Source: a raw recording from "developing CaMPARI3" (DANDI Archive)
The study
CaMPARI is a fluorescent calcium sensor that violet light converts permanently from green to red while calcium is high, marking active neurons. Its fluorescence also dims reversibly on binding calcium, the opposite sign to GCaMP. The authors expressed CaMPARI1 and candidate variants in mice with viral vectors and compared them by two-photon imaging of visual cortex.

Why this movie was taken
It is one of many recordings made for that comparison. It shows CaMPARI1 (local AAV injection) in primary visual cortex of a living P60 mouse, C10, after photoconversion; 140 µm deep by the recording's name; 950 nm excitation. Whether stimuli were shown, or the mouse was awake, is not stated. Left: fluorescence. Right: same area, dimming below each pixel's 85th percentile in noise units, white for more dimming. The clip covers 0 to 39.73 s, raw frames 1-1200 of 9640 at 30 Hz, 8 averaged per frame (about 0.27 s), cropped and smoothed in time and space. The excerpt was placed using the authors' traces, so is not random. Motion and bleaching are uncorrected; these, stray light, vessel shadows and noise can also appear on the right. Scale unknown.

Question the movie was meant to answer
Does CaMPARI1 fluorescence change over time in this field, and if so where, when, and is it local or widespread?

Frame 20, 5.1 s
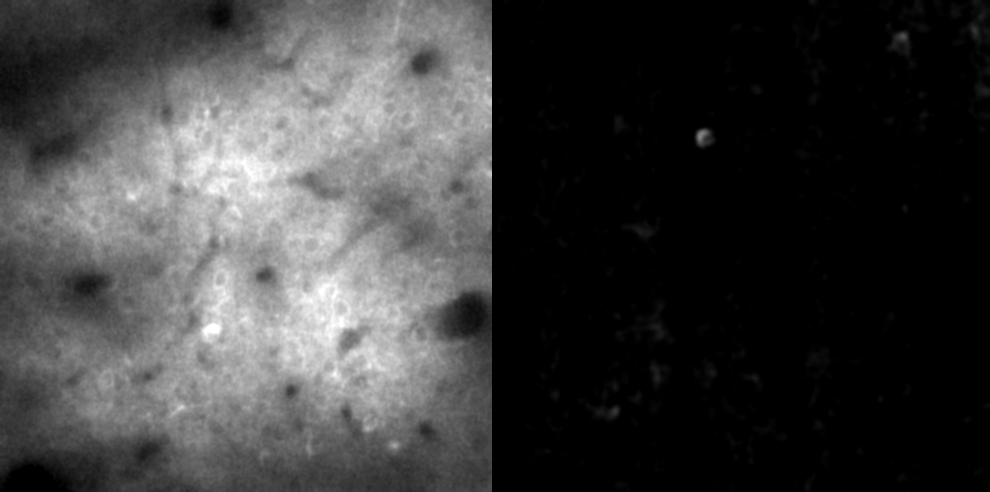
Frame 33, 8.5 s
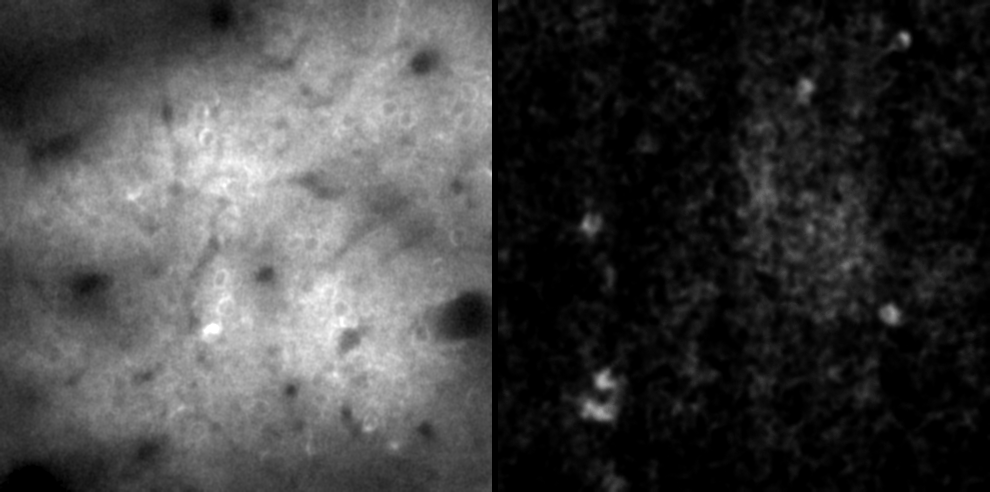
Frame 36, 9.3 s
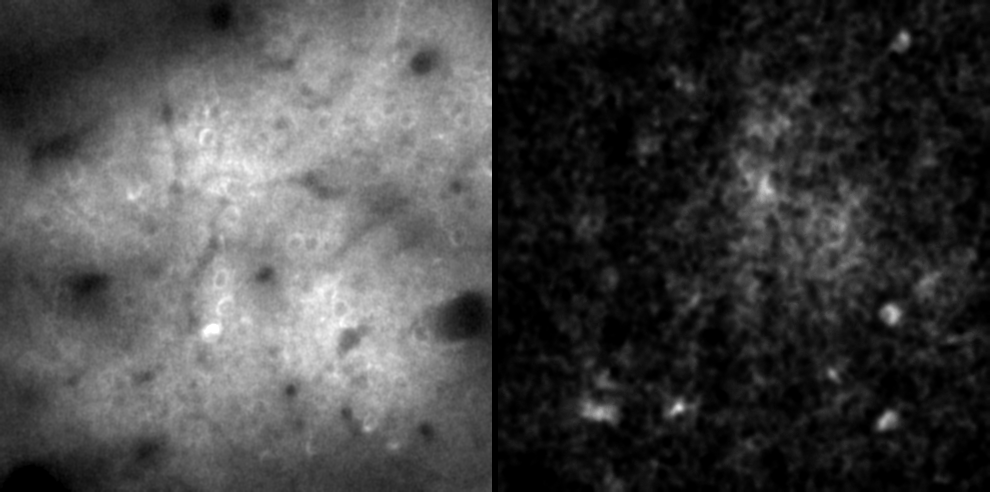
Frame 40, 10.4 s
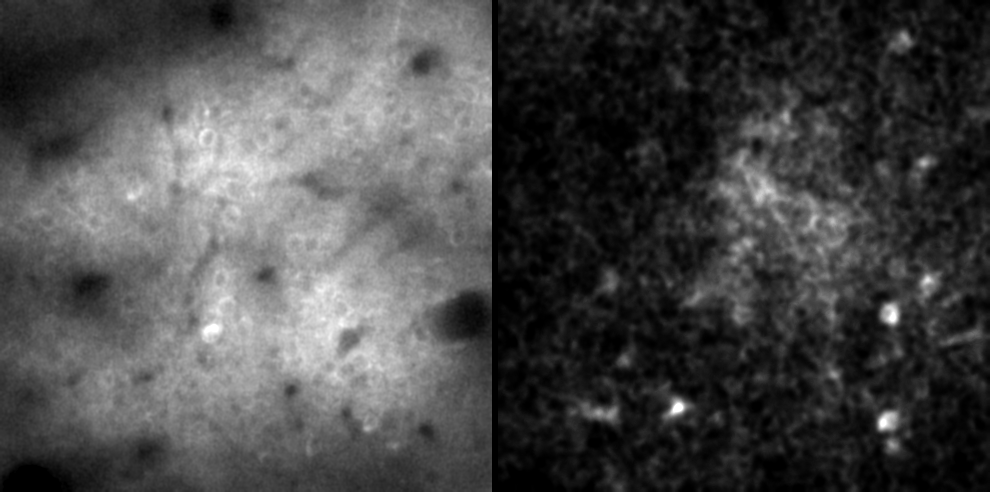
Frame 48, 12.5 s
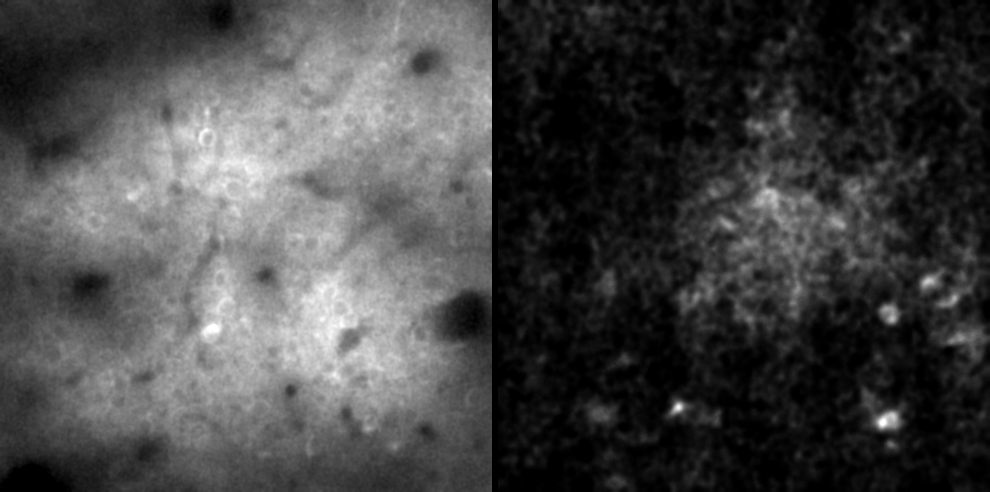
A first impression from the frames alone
Each round recruits a different cell set on a fixed clock, with one constant member. Seen: the site beside the thin bright process starts near 8.5, 20.5 and 32.5 s, about 12 s apart, and is strong every time. The isolated soma is strong in round 1, about half as strong in round 2 and not evident in round 3. The lower soma is strong only in round 1. The elongated soma is strong only in round 3. Inference: a shared clock with changing membership is what a sequence of different stimuli, such as grating directions, would produce in tuned V1 neurons. Simple adaptation would not add new strong cells. Three rounds are too few to exclude variable or spontaneous recruitment.

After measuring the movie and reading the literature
Changing cell groups dim on a 12-second clock
In this mouse's visual cortex the sensor dims every 12 seconds and partly different cells take part each time, as a routine sequence of moving-stripe images (4 s of stripes, 8 s of gray) could produce, although the file does not say what was shown and cell preference could not be tested.

CaMPARI1 dims when calcium rises. In this clip of mouse V1 the tissue dims three times, about 12 s apart, and the first reader saw different cells join each time. The test that would explain this, whether the same cells return with the same stimulus, cannot be run: no stimulus log exists, no clip spans eight trials, and no two clips could be matched to one field.

What is seen is mostly as described. After dividing each site by its surround, the site beside the thin process dims 12, 8 and 7% in the three rounds. A lower soma dims 13% in round 1 only; an elongated soma 6% in round 3 only. Random sites scatter by about 1%. Of 26 detected sites, 15 pass 5% in exactly one round and 3 in all. So the process site is not the only constant member; the lowest soma answers every round and grows. Nor do all cells keep the clock: 19 of 35 local events rise outside the expected window, and locking in this movie alone is not significant (p = 0.07). The regular signal is a field-wide dimming of about 6%.

The other movies show where the clock comes from. In each recording's own time, a field-wide drop comes 7.3-9.1 s into the 12 s cycle in 15 of 15 expected cycles of five recordings from three animals. In the four recordings other than this one and a noisy one, a shared template explains 54% of variance, against 16% with random phases (p = 0.003) and 12% when aligned by clip start, so excerpting did not make it. Against this, 7 of 19 drops are off-phase, the noisy sixth recording does not align, and local events in 15977366 do not follow the cycle (2 of 20). Pooled local events still do, 52 of 113 against 25 expected (p = 0.0008).

A brain rhythm would not start at one phase in three mice, so I infer that the rig sets the pace. The nearest paper opened, PMC9871923, used the same sensor, wavelength and frame rate with 4 s gratings in eight directions and 4 or 8 s of gray. Gray first predicts onset at 8 s, as seen. The record names no stimulus, and its length does not fit forty 12 s trials.

Why membership changes remains open. Successive directions would recruit different tuned cells, and adaptation alone cannot add a new cell; but ordinary variability could. I put the stimulus clock at about 90% and tuning as the main cause at about 55%. This is an expected result of a routine test; the full recording with its stimulus order would decide.

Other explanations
1. Trial-to-trial variability or spontaneous firing decides which cells join a stimulus-locked trial. FOR: 19 of 35 local events in main outside the window, locking of main alone p = 0.07, three rounds only. AGAINST: some all-or-none members rise in phase (lower soma 9.1 s, elongated soma 8.9 s modulo 12). About 40% as the main cause; it surely contributes.
2. Adaptation or an early high-activity state. FOR: 16 sites in round 1 against 6 and 6; lower and isolated somata fade. AGAINST: the elongated soma is new in round 3 and the lowest soma grows. About 5% as the whole account, likely a partial one.
3. Slow anesthesia state or vasomotion near 0.08 Hz as the clock. FOR: field-wide and slow; large vessel and dark corner also change (7%, centre 11%, left 3%), so blood or out-of-focus signal may add to the diffuse part. AGAINST: phase fixed to recording start in three animals. About 5%.
4. Monitor light leak, motion, focus, or processing. AGAINST: ramps over about 3 s, regionally unequal, shifts at most 0.05 px. Eight-frame averaging and 0.40 s smoothing blur onsets by a fraction of a second but cannot make 12 s cycles or choose cells; excerpt placement fails the control (12% against 54%). It did select a clip rich in dips, so site numbers are not representative. z-focus not excluded for the diffuse part and vessel edges. About 3%.

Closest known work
PMC9871923 (opened, checks: Methods, part of Results, Figure 4 caption) is the nearest: CaMPARI1 in mouse V1, 950 nm, 30 fps, 8 directions of 4 s drifting grating with 4 or 8 s gray, 5 repeats. Same: the sensor dims during gratings and some cells are selective (tuned fraction 0.125, oriented 0.086). The Figure 4A caption describes example traces from tuned and oriented cells, so by its wording it shows this kind of response. Differs: other mice, stimulus identity known, no round-by-round membership in the passages read. What is left as new: only single-trial membership in one more recording, without stimulus identity.
PMC5519560 (abstract in search only): grating-driven neuropil in mouse V1 is strong and more reliable than nearby somata; relevant to the field-wide part; OGB/GCaMP6s.
PMC6202339 (CaMPARI2) and PMC10570384 (CaMPARI in freely moving mice): search results only, not opened.

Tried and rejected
Periodicity of drop times pooled from all movies gave 6.04 s as best, 12 s second, because extra drops occur within cycles and the noisy 15977353 added spurious ones; the waveform-template scan gave 12.05 s. Pooled local events in a check were dominated by 325 events from 15977353, whose brightening control found as many sites (160 against 158), so it was dropped. In 15977351 the sign control also failed in a check (22 brightening against 17 dimming sites), so its local events are weak evidence. In 15977366 local events do not follow the 8-11 s window. Matching fields to compare trials eight apart failed.

